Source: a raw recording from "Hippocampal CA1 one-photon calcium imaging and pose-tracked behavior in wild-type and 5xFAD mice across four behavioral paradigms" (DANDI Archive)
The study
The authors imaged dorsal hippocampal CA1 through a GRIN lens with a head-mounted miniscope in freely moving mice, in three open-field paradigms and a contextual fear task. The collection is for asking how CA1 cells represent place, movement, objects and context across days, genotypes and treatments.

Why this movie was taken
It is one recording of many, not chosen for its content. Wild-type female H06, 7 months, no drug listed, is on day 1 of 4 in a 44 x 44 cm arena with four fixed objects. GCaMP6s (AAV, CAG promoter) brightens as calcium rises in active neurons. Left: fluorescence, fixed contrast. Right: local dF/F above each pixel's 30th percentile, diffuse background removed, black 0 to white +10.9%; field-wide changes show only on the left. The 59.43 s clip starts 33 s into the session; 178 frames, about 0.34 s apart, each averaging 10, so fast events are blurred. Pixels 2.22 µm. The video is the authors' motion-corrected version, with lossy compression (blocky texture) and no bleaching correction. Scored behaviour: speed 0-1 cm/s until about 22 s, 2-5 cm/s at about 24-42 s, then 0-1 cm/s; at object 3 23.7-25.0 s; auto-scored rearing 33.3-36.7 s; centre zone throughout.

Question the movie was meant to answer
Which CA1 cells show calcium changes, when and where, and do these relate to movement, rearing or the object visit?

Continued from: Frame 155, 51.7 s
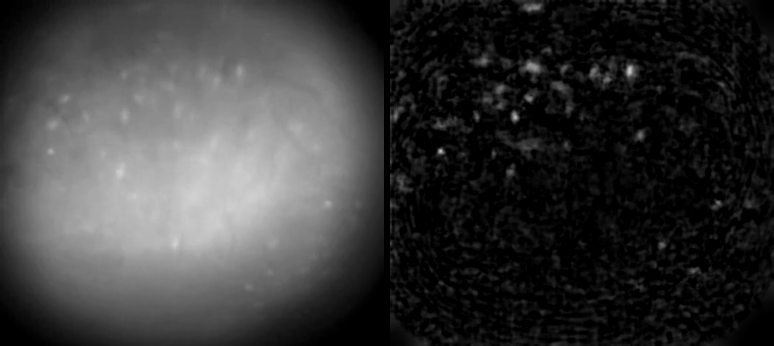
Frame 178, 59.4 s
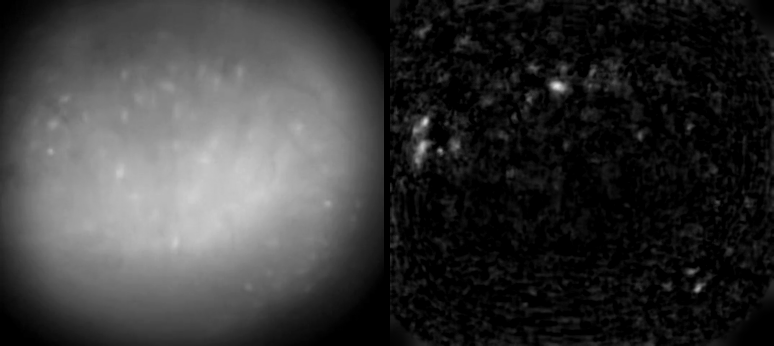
CA1 narrows to one strongly active cell, then recruits a local edge group while the mouse stays almost still, and most of these are cells used before. The inward cell that brightened at 14.8 s and again at about 45 s jumps up a third time, within about a third of a second near 53 s, and remains bright to 59.4 s, also showing in raw fluorescence. More than 6 s of raised calcium suggests repeated firing or slow clearance, and this cell also faded slowly after its first rise, so prolonged signals need neither walking nor rearing.

Another inward cell, the one that had brightened at 49.0 s, rises again from 51 s, stays up until about 54.7 s and fades over the next 1-2 s, while most cells active at 51.7 s dim by 56.7 s. On the opposite side, one small cell stays raised before an adjacent one overtakes it by 59.4 s.

Near the edge, one signal appears by 58.1 s and a cluster by 59.4 s, as the small edge spot recovers. Two parts of the cluster sit where two edge neighbours fired at 44.7 and 45.0 s, which supports renewed, perhaps shared, recruitment over tissue movement. Across the clip, turnover continues through rest, walking and rearing, and single episodes cannot assign cells to a behaviour.

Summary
CA1 pyramidal cells receive CA3 and entorhinal input while interneurons limit their firing; GCaMP6s reports the resulting calcium with a slow decay. In this clip, small sets of cells took turns being active, and many were used more than once. During initial near-stillness (0-22 s), one edge cell fired at 1.7, 11.1 and 18.5 s, and a slowly fading inward cell rose at 14.8 s. A neighbouring cell switched on at 22.5-22.8 s, just before walking, and several cells joined nearly together at 24.5 s, during the object visit. Cells from the rest period then fired again, including the leader of 7.7 s, and a deeper cell rose at 26.9 s. Over the same time raw fluorescence across the whole field rose to about 27% above rest by 28 s. It stayed above 20% until rearing began, then fell to about 8% by 36 s. Rearing brought partial replacement: a compact cell rose at 34.2 s and stayed high until about 40 s. Activity thinned as the mouse stopped near 42 s, then resumed from 44.7 s, partly in cells seen in the first rest period.

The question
Partly. The movie shows clearly which cells had calcium changes and when. Counting sharp onsets in the brightest spots gives about 2 per second during 24-42 s against 0.9 per second before 22 s and 0.7 after 44 s, with the most (about 4 per second) in the first 4 s of walking. Walking or changing position therefore seems to favour recruitment, but there was only one walk. Cells were not cleanly divided by behaviour: two fired both at rest and while walking, whereas at least three (at 0 and 47 s, at 6.4 and 48.7 s, and at 14.8, 45 and 53 s) had onsets only in stillness. The grouped rise at 24.5 s falls within the object visit, but the 22.5 s onset precedes it and later rises follow its end. Rearing overlaps some onsets (33.9-34.2 s), yet others began just before it. One visit and one rear cannot establish tuning.

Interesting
First, the field-wide rise is the largest event in the recording and the background-subtracted dF/F hides it. Vessel shadows kept their contrast while steady somata stood out less, which favours light from out-of-focus tissue or neuropil over blur or blood volume alone. In two clips of another mouse the field also brightened with walking, but this mouse fluctuated by more than 10% while nearly still on day 3. The change is certain; its neural origin is moderately likely. A calcium-independent reference channel would test it.

Second, the same cells returned after 7-40 s, often at rest. Confidence is fairly high, since the spots overlap within about 5 µm, though one-photon imaging can merge stacked cells. This could be replay-like reuse, place firing at a resting spot, or higher excitability. Ripple recording and position data across the session would separate these.

Third, transient durations differ: some cells fade within about 2 s, while others stay bright 6 s or more, and one inward cell faded slowly at 14.8 s and persisted again at 53 s. Continued firing or slow calcium clearance could explain it. A group of small somata rose and fell slowly together from about 27 s to the end, which may be shared drive or an axial shift. Simultaneous electrophysiology and two-photon imaging would help.

